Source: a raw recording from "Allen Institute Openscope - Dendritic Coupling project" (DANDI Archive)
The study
Awake head-fixed mice, free to run on a wheel, watch Gabor-patch sequences or natural movies while two cortical depths are imaged at once. Mice are habituated to regular patterns that are violated in later sessions, to test predictive coding ideas about coupling between apical dendrites and somata.

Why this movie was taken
It samples a session without violations. Male mouse 656228 (Cux2-CreERT2;Camk2a-tTA;Ai93, 95 days old), anteromedial visual area; two-photon GCaMP6f in layer 2/3 pyramidal neurons, brighter when calcium rises. Left: nominal 50 µm, aimed at apical dendrites (may include upper somata). Right: nominal 150 µm, aimed at cell bodies. Contrast is fixed but set separately; a bright cell can ghost at the same spot in the other panel. Blank screen 0–9.9 s, then Gabor sequences to 50.1 s (four 0.3 s images, 0.3 s blank, every 1.5 s). Mean running reached 4–5 cm/s in the 5–7.5, 12.5–15 and 45–47.5 s bins, and was 0 from 17.5 to 32.5 s. Motion-corrected and denoised by the authors; 3 raw frames (9.5 Hz) averaged per frame, about 0.31 s each, so faster changes blur. Scale not recorded; the view may be rotated or mirrored.

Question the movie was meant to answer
How does activity in each plane behave during blank screen, regular sequences and running, and do the planes change together?

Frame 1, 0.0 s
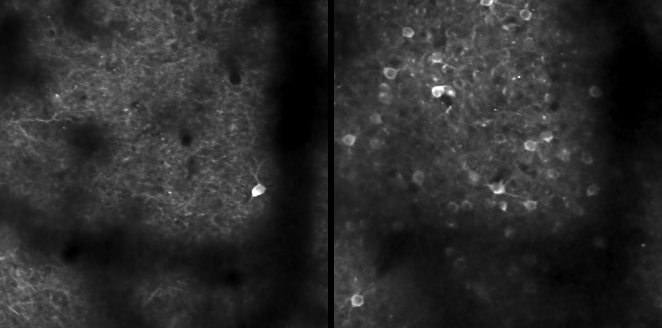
Layer 2/3 pyramidal neurons of a higher visual area are being sampled at two levels: the superficial plane, where apical tufts gather feedback and other long-range input, and the deeper plane, where somata integrate it with basal input and fire. Spikes open voltage-gated calcium channels, and in dendrites NMDA receptors and local or back-propagating spikes add calcium; GCaMP6f reports these rises and decays over hundreds of milliseconds. The experiment asks whether the two levels rise together with regular Gabor sequences and with running. Running often raises activity in primary visual cortex, but in the anteromedial area its average correlation with activity during stimuli was negative, with single cells tuned either way (PMC8967903).

Now the screen is blank, so anything active is spontaneous or state-driven. The superficial plane is a mesh of fine neurites plus one bright soma with a process rising from it, probably a high-lying layer 2 cell. The faint soma at the matching spot in the deep plane may be its ghost. Deeper, many somata appear as rings because the indicator stays out of the nucleus, and a few, including an adjacent pair and a cell with thick dendrites, are much brighter. One frame cannot separate high calcium from high expression. Pial vessels absorb light, leaving broad shadowed bands where neurons are hidden rather than silent.

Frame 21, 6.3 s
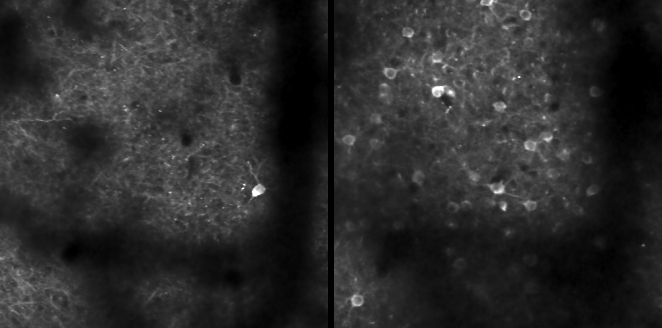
Several cells become active in the middle of the blank period, as the mouse goes from barely moving into its first faster running bin. In the deep plane, one soma that was almost invisible begins to brighten by about 4.7 s, is clear by 5.4 s and is brighter at 6.3 s, while nearby rings hold steady. This fits a calcium rise from repeated spiking better than a shift in focal depth. A soma beside the large vessel shadow has a smaller, briefer rise at 4.1–4.4 s, and the small soma near the cell with thick dendrites rises at 5.4–6.0 s. The bright adjacent pair barely changes, so its brightness probably reflects high expression or resting calcium, although the core of its brighter member is clipped. One ring at the field's edge dims within the first 0.6 s, perhaps an earlier transient decaying.

In the superficial plane, several long, thin dendrites across the vessel shadow from the main mesh brighten along their lengths at 4.4–4.7 s and fade by 5.4 s. Puncta beside the bright soma then light up and stay active. The whole-branch signal fits a dendritic spike or back-propagating somatic spikes, and it shows that these dendrites can be active without any image. The puncta are probably active spines or dendritic segments, though running-related axial motion could contribute.

The two planes therefore change together in time, but sparsely. Arousal or running could drive both, and nothing here links these dendrites to the newly active somata.

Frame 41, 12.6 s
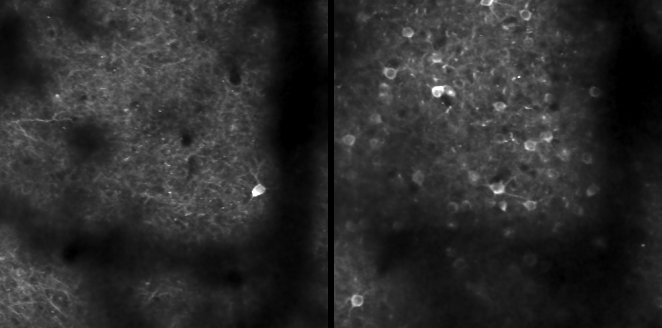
The long dendrites that were active during the blank screen become active again around the start of the Gabor sequences, while most deep somata hold steady. Across the vessel shadow from the main mesh, they begin to brighten at about 9.8 s, are clear at 10.1–10.4 s, brighten again and more strongly at 11.7 s, early in the second sequence, and have largely faded by 12.6 s. Calcium rising along whole lengths fits a dendritic spike or back-propagating somatic spikes better than isolated spine input. Because the first rise starts almost at image onset, leaving little time for a visual response, and the same dendrites lit up at 4.4 s without images, spontaneous activity is at least as likely as visual drive. The nearest bright deep soma does not change, so the parent cell is probably elsewhere or out of plane. A spot beside the central vessel, active at 6.6–6.9 s, flares again at 10.4–10.7 s.

The puncta beside the bright superficial soma are gone by 8.5 s, as expected of calcium transients. The deep soma that lit up earlier fades from 6.6 s and is nearly dark by 7.6 s, about when faster running ends; it rises again at 12.0 s and is bright by 12.3–12.6 s as running resumes. That repeat suggests running modulation. Running-related axial motion is the main alternative, but it would have to spare the neighbouring rings.

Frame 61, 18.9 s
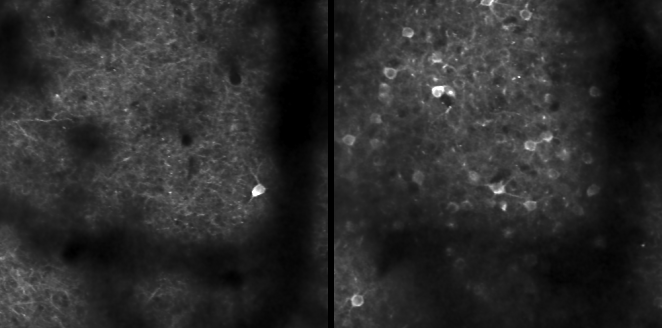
Deep neurons are active at overlapping but different times while the mouse runs. The soma that had reappeared by 12.6 s dims from 13.6 s and is nearly gone by 14.8 s, along with short, bright processes nearby that may be its dendrites. As it fades, the ring beside the large vessel shadow, which had a small rise in the blank period, flares strongly at 13.9–14.2 s; the small soma near the cell with thick dendrites and a cell cut by the field's edge rise more weakly with it at 14.2 s. The flare is back near baseline at 15.8 s. Such rise and fall within about two seconds fits brief spike bursts followed by calcium clearance. Because one cell fades as others peak while neighbouring rings hold steady, a shared axial shift seems unlikely.

The flare begins about 0.7–1.0 s into a Gabor sequence but is not seen at similar phases of the next two, so regular visual drive is unproven. Running is known only as 2.5 s means, so whether the first soma faded during running or as the mouse slowed cannot be told.

In the superficial plane, a short dendritic segment brightens at 16.7 s and a lone punctum at 18.0 s, both transiently and with no clear deep partner. With running at zero after 17.5 s, no new deep soma becomes active, while the constantly bright cells stay bright.

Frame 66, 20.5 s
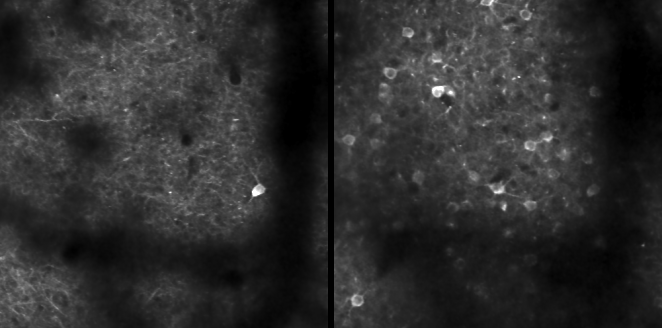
With the mouse still, small pieces of the superficial dendritic mesh become active one after another, and one deep soma fires briefly. At 19.5 s two or three puncta light up just beside the small central vessel, and another flares below the bright superficial soma; all have largely faded by 19.9 s. At 20.2 s a short segment nearer the large vessel shadow brightens, and it is still brighter at 20.5 s. Such small, separate signals fit local calcium entry through NMDA receptors or voltage-gated channels in spines or short dendritic stretches, but a longer active branch crossing the thin optical plane would look the same.

At 150 µm, a dim soma cut by the field's edge more than doubles in brightness at 19.9 s and has mostly cleared by 20.5 s, as after a short spike burst. The other somata stay quiet. It follows the puncta and precedes the segment, and lies far from both, so this coincidence does not link the planes.

The puncta appear mid-sequence and the segment around the blank gap, so no common stimulus phase emerges. Because all of these occur without running, neither superficial nor somatic transients require locomotion or its brain motion.

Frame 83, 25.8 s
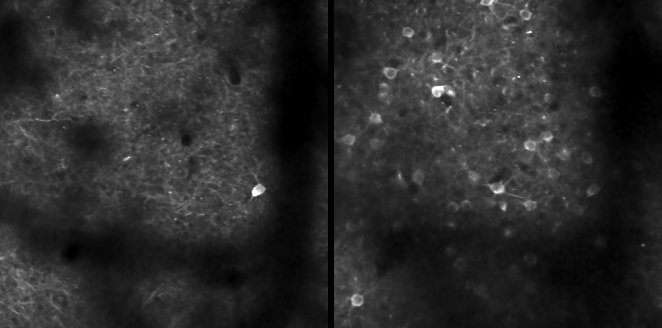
With the mouse still, deep somata and superficial dendrites each fire briefly, twice at the same time. In the superficial patch across the vessel shadow, the long dendrites that were active in the blank period and around the first sequences brighten again at 21.4–21.7 s. In the same frames the upper of two dim, stacked deep somata rises by about a third and is back at baseline by 22.1 s. The same dendrites become brighter still at 24.0 s and are largely gone by 24.9 s, but this time that soma stays quiet, which argues against its being their parent. Such repeated signals along one branch fit dendritic spikes or back-propagating somatic spikes.

At 25.5–25.8 s another dim deep soma brightens while its neighbours hold steady, so it has probably just fired a short burst. A nearby process and a separate small spot also brighten, as does a short superficial segment. The planes coincide again, but the structures do not line up and could belong to different cells.

Locomotion is evidently not required for somatic transients. The three moments fall at different points within the Gabor sequences, so regular visual locking remains unproven.

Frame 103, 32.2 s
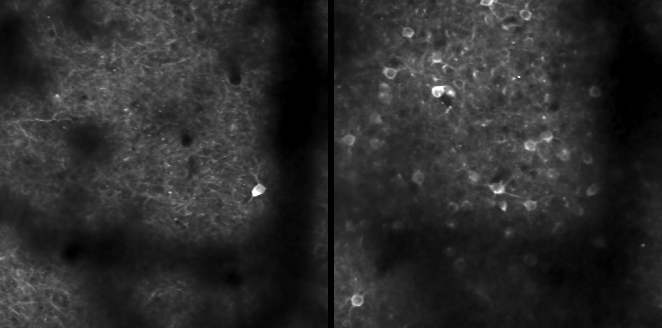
The deep soma's calcium rise ends, and the network returns to sparse, quiet activity while the mouse stays still. The cell is already near its dim baseline by 26.8 s, as is the small separate spot, while the nearby process is weaker and almost gone by 28.1 s. The superficial segment is also gone by 26.8 s. Clearance within about a second fits a short spike burst, with pumps and exchangers then removing calcium. The planes fall quiet together, but this still does not show that they belong to the same cell.

The soma stays dim at 29.0 and 32.2 s, soon after the sequence phase at which it was bright, which weakens the case for a response to every regular sequence, although brief or single-spike responses could be missed. Superficially, only a small punctum below the bright soma appears, at 28.1 s, without a clear deep partner. The adjacent pair and other bright cells remain steady, further supporting high expression or resting calcium. Low, selective firing is common in layer 2/3; habituation may contribute, but this recording cannot test it.

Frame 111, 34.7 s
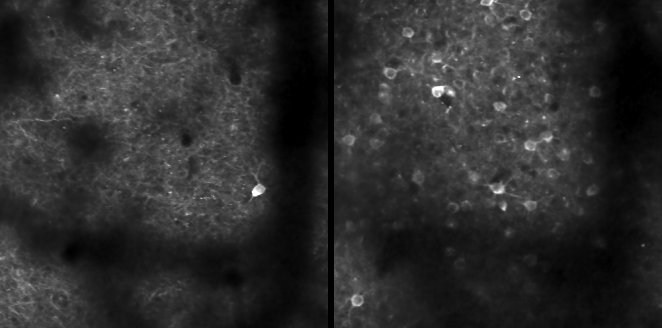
The layer 2/3 neuron that was active in the two earlier running bouts fires again as running resumes, while its neighbours stay quiet. Its deep soma, dark throughout the stationary period, is barely visible at 33.1 s, faint at 33.4 s, clear by 33.7 s and still bright at 34.7 s. That rise and sustained signal suggest continued spiking, or a large calcium load not yet cleared. It is the same cell in the same place as at 5.4–6.6 s and 12.0–13.6 s, and each episode falls in or at the edge of a bin with faster running, so a link to running or arousal is now more likely than chance firing. Because nearby rings and the bright adjacent pair hold steady, a focal shift is unlikely.

Superficially, the long dendrite in the patch across the vessel shadow brightens again at 33.1 s, before the soma, and fades by 33.7 s. A different short segment in the main mesh is then briefly active at 33.7 s. Neither lies directly over this soma, and the long dendrite was also active when the soma was dark, at 24.0 s, so closeness in time does not make them one cell.

The somatic rise begins late in one sequence and outlasts the blank into the next. The cell's first episode came during the blank screen, so images are not needed to activate it.

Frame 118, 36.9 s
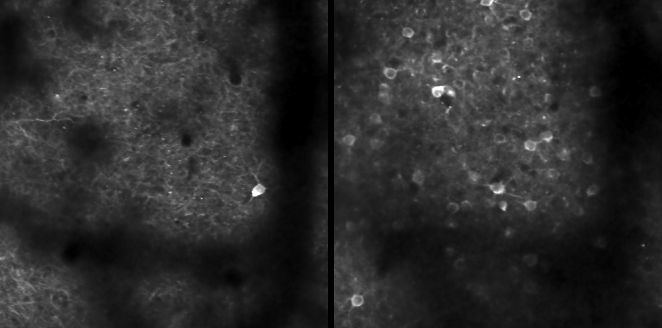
The running-associated layer 2/3 neuron stops firing as the mouse becomes still again, and its calcium is being cleared. Its deep soma is still bright at 34.7 s, dimmer at 35.0 s, barely visible at 35.3 s and almost lost in the background by 35.9 s. Mean running falls to zero from 35.0 s, as it did when the cell dimmed in the blank period. Because most of the signal disappears within about 0.6 s after roughly a second of brightness, spiking probably continued until near 34.7 s. A single large calcium load clearing slowly now seems less likely. Pumps and exchangers would then return calcium to rest.

The cell stays dark through 36.9 s, including the late phase of the next full sequence, the phase at which this episode began. It is therefore not driven reliably by each repeat, although weak responses could be missed. Its timing follows running better than it follows the images.

Neighbouring rings and the bright adjacent pair hold steady, so the fall is specific to this cell. The superficial mesh shows no clear matching rise or fall, so this somatic event ends without a visible dendritic counterpart at 50 µm.

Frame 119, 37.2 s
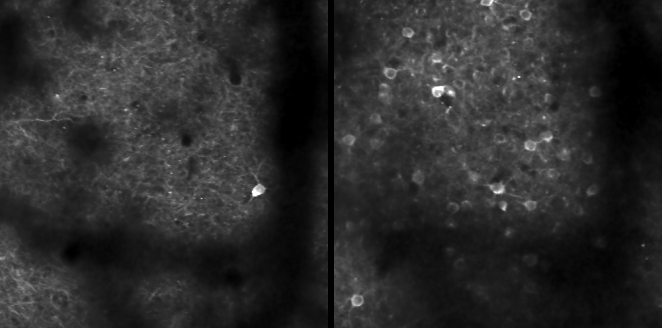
Little changes as a new Gabor sequence begins: no deep soma is recruited, and the adjacent pair and other bright cells hold steady. The clearest superficial structure is a long, thin, forked neurite beside the large round vessel, probably a dendrite. It stands out from the mesh at both 36.9 and 37.2 s.

This neurite has been visible since the first frame at almost the same brightness, through running, rest, blank screen and images. A calcium transient would have cleared within a second or two, so its brightness is best read as strong, steady labelling of a process lying within the optical plane rather than as activity. Bright and active are different things with this indicator: activity shows as a change against the structure's own baseline.

Both planes are therefore quiet about 0.3 s after the first image, so this image onset evokes no visible response at either depth, although single spikes in a few cells could be missed.

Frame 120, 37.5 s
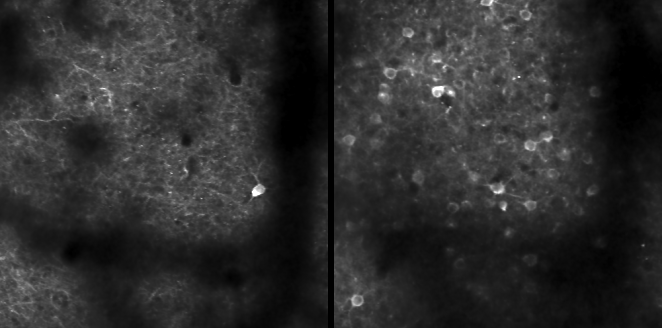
Several superficial dendrites and deep neurons become active together within about 0.3 s, a broad event across the planes while the mouse is still. Near the forked neurite, a long, thin, branched process emerges from the mesh, and a curved, beaded stretch beside it becomes much brighter. A separate short piece lights up beside a small vessel farther away. Neighbouring puncta and the mesh barely change, so a focal shift is unlikely.

At 150 µm, the lower of two dim, stacked somata brightens by more than half, a very dim soma nearby becomes visible, and fine processes light up directly beneath the base of the superficial branch. Those deep processes run in different directions from the branch above, so they are not just its ghost.

The superficial stretches could belong to one tuft in which a dendritic spike or back-propagating somatic spikes opened calcium channels along several branches. The processes below its base could be dendrites of the same cell, with a soma between the planes, but that join is not imaged. The distant piece may belong to another cell sharing input. Some of these thin processes could also be axons.

The event comes about 0.6 s into a sequence, a delay compatible with visual drive but unproven by one occurrence. It occurs without recorded running.

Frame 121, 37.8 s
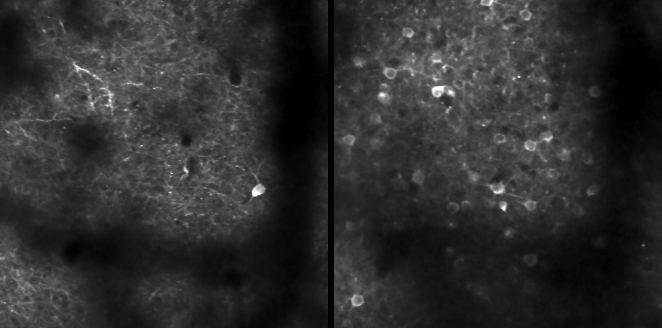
Calcium keeps rising through what now looks like one branching dendritic tuft, and several deep neurons peak or climb with it. The long branched process brightens along its length to about three times its resting level, a second branch from the same fork becomes clear, and the beaded stretch nearly joins its far end. This strengthens the one-tuft reading and favours a dendritic spike or back-propagating somatic spikes over scattered spine inputs. The further rise since the previous frame need not mean sustained drive: each frame averages about 0.3 s, so an event starting late in the last one would look the same.

A short segment beyond the tuft and the distant piece beside the small vessel also brighten, though they may belong to other cells. The forked neurite stays steady.

In the deep plane, the lower stacked soma has more than doubled, the very dim soma nearby is clear, and the small soma near the cell with thick dendrites and one or two rings rise more weakly. The fine processes beneath the tuft's base stay bright. The planes are therefore strongly co-active here, across several cells, so shared network drive is likely; a direct link between this tuft and one soma is possible but not shown. This is about 0.9 s into the sequence, so visual drive remains possible but unproven.

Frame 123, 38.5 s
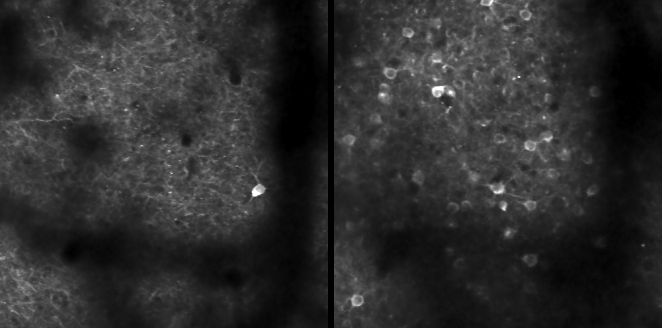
The shared event ends, and the superficial tuft and deep neurons clear their calcium at different times. The long branched process and the beaded stretch fade together, clearly weaker by 38.1 s and almost back in the mesh by 38.5 s. This shared rise and fall strengthens the one-tuft reading, and such quick clearance suggests that the driving spikes, dendritic or back-propagating, stopped soon after 37.8 s. The segment beyond the tuft and the distant piece beside the small vessel fade over the same period, which hints at common drive or a shared parent cell without proving either. The forked neurite stays bright, as expected of steady labelling.

At 150 µm, the very dim soma and the processes beneath the tuft's base decline in step with the tuft. The lower stacked soma peaks one frame later, at 38.1 s, and is falling at 38.5 s, while two dim cells near the vessel shadow are only now brightest. Somata can clear calcium more slowly than thin dendrites, but the latest cells were probably recruited after the first ones.

The fade spans the blank gap, as expected if the images drove the event, but one cycle cannot show this.

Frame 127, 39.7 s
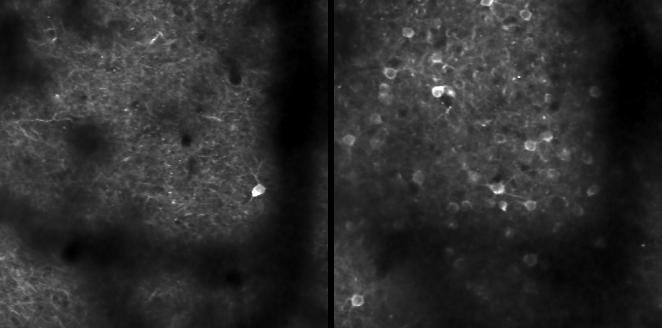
The tuft fails its repeat test: it stays quiet about 0.6 s into this sequence, at 39.1 s, and neither the lower stacked soma nor the very dim soma rises with the images again. Regular images therefore do not drive this group reliably, although a weaker response could be missed. Different superficial dendrites become active instead. A short, thick stretch in the mesh far from the bright soma is faint at 39.4 s and bright by 39.7 s; a thin segment beyond the central vessel and a small curved piece at the mesh's far edge brighten with it at 39.7 s. Their near-simultaneous rise suggests shared input, one branching cell or an arousal change, but separate cells spiking by chance would look the same. The rise starts late in the sequence and runs into the blank gap, later than the tuft's, so no common phase emerges.

At 150 µm, one of the two dim cells near the vessel shadow has lost most of its calcium by 39.1 s, and the other clears more slowly. A dim soma cut by the field's edge is brightest at 39.1–39.4 s, just before these dendrites, and far from them. No soma clearly peaks with the three pieces, so somatic and dendritic activity are not matched here.

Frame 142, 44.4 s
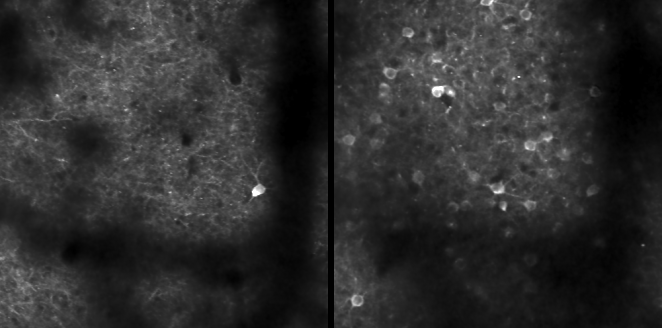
The three separate superficial dendritic pieces repeat their joint activity, so they probably belong to one branching tuft or to cells sharing strong input; chance now looks a poor explanation. The thick stretch, the thin segment beyond the central vessel and the curved edge piece have faded by 40.3 s, rise together from 42.6 s, peak at 42.9 s, and fade again by 43.5 s. A dendritic spike or back-propagating spikes could carry calcium into all three. Both rises fall late in a sequence or in its blank gap, but the pieces are quiet at that phase of the sequence between, so they do not respond to every repeat.

At 150 µm, a previously dim soma and a ring beyond the vessel shadow, both weakly raised after the tuft event, brighten at 41.0–41.3 s and fade by 42.2 s, a likely brief burst in each while these dendrites are silent. The upper stacked soma and another ring then rise at 42.9–43.2 s, alongside the dendritic pieces but without an anatomical link.

From 43.8 s the soma that was active in each earlier running bout brightens again, now in a bin with slow running, and is still raised at 44.4 s, while most nearby rings change little. Superficially, a short segment beside the broad vessel shadow stands out at 44.4 s.

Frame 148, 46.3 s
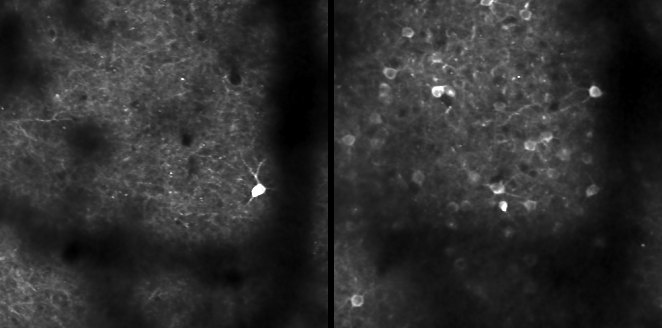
Three layer 2/3 neurons begin firing almost together as the mouse runs faster, a broad change across both planes. In the superficial plane, the bright soma and its dendrites gain signal from 45.7 to 46.3 s, so calcium is rising throughout this cell and its brightness is not just high expression. At 150 µm, the soma beside the vessel shadow brightens over the same time, and long dendrites running from it into the tissue light up along their lengths, as expected if back-propagating spikes open calcium channels there. The small soma near the cell with thick dendrites also brightens sharply, and a cell cut by the field's edge peaks at 46.0 s. These three deep cells also rose together at 14.2 s, in an earlier running bin, so they may share a running- or arousal-related input. The adjacent pair and most other rings hold steady, so axial motion is a poor explanation. The deep soma at the spot matching the bright superficial cell rises with it, as expected of its ghost.

Recruitment remains selective: the neuron that was active in every earlier running bout peaks at 45.1–45.4 s and fades as these cells rise. The rise begins around the blank gap and continues into the next sequence, leaving visual drive unproven. The planes coincide here through separate somata, without demonstrating coupling between a soma and its own tuft.

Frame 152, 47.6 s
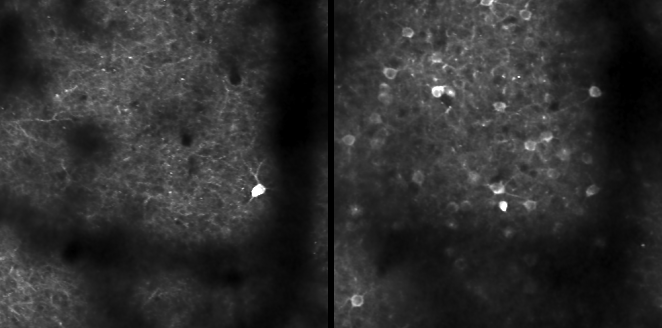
The neurons that rose together now part ways, so their shared start did not lock them into one time course. At 150 µm, the soma beside the vessel shadow peaks around 46.7–47.0 s, then fades with its long dendrites, which are nearly lost by 47.6 s. Their joint decline supports one cell whose spikes also loaded its dendrites with calcium. The small soma near the cell with thick dendrites stays very bright, and so does the superficial soma while its branches dim; both cell bodies are saturated in the display, so their own decay may have begun unseen.

Meanwhile the running-associated soma, between the adjacent pair and the fading soma, rises a second time within this bout, from 47.0 to 47.6 s, while most neighbours hold steady. It is the cell that peaked at 45.1–45.4 s, so it is recruited again rather than newly. It starts late in one sequence and continues through the blank, giving no clear visual locking. A very dim soma far across the deep field also flares briefly at 47.3 s.

Superficially, a short segment in the mesh is active at 46.7–47.0 s and gone by 47.3 s, without a deep structure that matches it.

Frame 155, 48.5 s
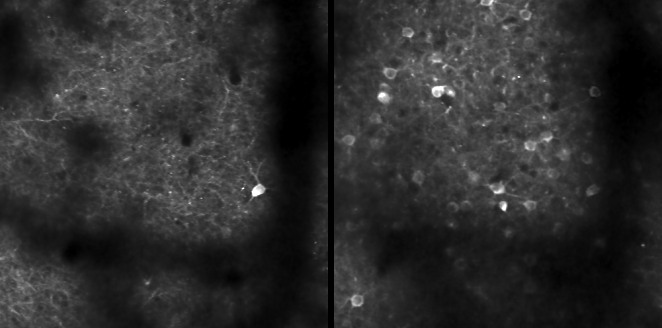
Layer 2/3 activity returns to a cell from the earlier tuft event as the recently active cells clear their calcium. At 150 µm, the lower of the two dim, stacked somata beyond the adjacent pair begins to brighten at 47.9 s, jumps by 48.2 s and is brightest at 48.5 s, probably from a spike burst; its upper neighbour barely changes. This soma also fired at 37.5–38.1 s together with the branching superficial tuft, but now its rise is at least as strong and the tuft stays silent. It is therefore probably not the tuft's parent, or its spikes do not always load that tuft; shared drive explains the first coincidence better.

The soma beside the vessel shadow and the running-associated ring both drop by 48.2 s. The small soma near the cell with thick dendrites also dims, as does the bright superficial soma, whose edge becomes distinguishable; its spiking has probably slowed or stopped.

Superficially, a long dendrite beside a small vessel brightens along its length at 47.9 s, peaks near 48.2 s and is fading by 48.5 s, while short segments near the bright soma flash at 48.2 s. Extended calcium entry fits a dendritic spike or back-propagating spikes. The rises coincide across planes about 0.5–0.8 s into a sequence, but lie far apart, so shared drive is possible and soma–tuft coupling remains undemonstrated.

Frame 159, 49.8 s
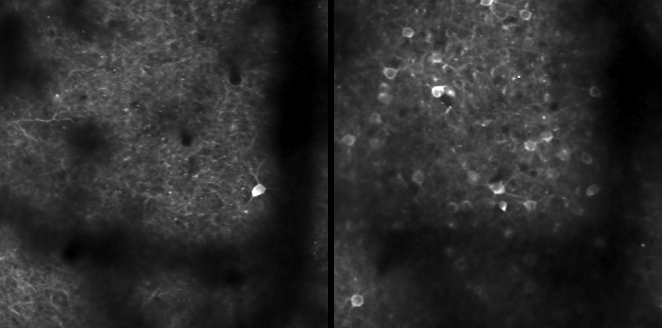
Layer 2/3 drops back toward sparse baseline activity as the last recruited neurons clear their calcium, and no new deep soma clearly takes over. The lower stacked soma is still bright at 48.9 s, falls sharply by 49.2 s and is almost level with its upper neighbour by 49.8 s, so its burst probably ended before the final sequence began. The ring that fired before it fades from view by 49.2 s. The small soma near the cell with thick dendrites dims more gradually, consistent with a larger calcium load or some continued spiking.

Superficially, the long dendrite beside the small vessel loses its signal over the same period. A punctum below the bright soma, near the end of its descending process, peaks at 49.5 s, perhaps local calcium entry, without a clear deep partner.

Both planes therefore quieten through the final sequence's images, which argues against strong, reliable drive by each regular sequence. Their shared decline does not demonstrate soma–tuft coupling.

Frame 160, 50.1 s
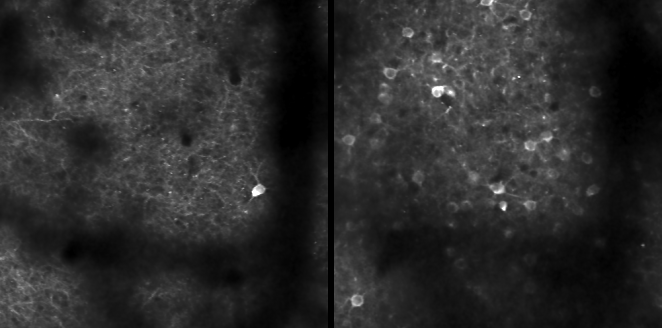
Layer 2/3 stays near its sparse baseline as the final sequence's last image ends. No deep soma is newly recruited, and the stacked pair stays dim and nearly matched, so the lower cell has cleared most of its burst calcium. The small soma near the cell with thick dendrites remains bright and is slightly brighter than a moment ago, leaving slow clearance, renewed spiking or a high resting signal possible. The adjacent pair is unchanged.

Superficially, the bright soma and its branches hold steady, and no new dendritic segment lights up. The long, thin neurite that stood out from the mesh throughout is still visible, as expected of steady labelling.

The planes are therefore quiet together, but shared quiet says little about coupling. Across the recording, activity was sparse and often recurred in the same cells, without reliable locking to the sequences. One deep soma followed the running bouts closely, others joined only some of them, and the tuft event and several single-cell events came without running. The planes shared their two broadest events, but no superficial tuft was traced to a deep soma.

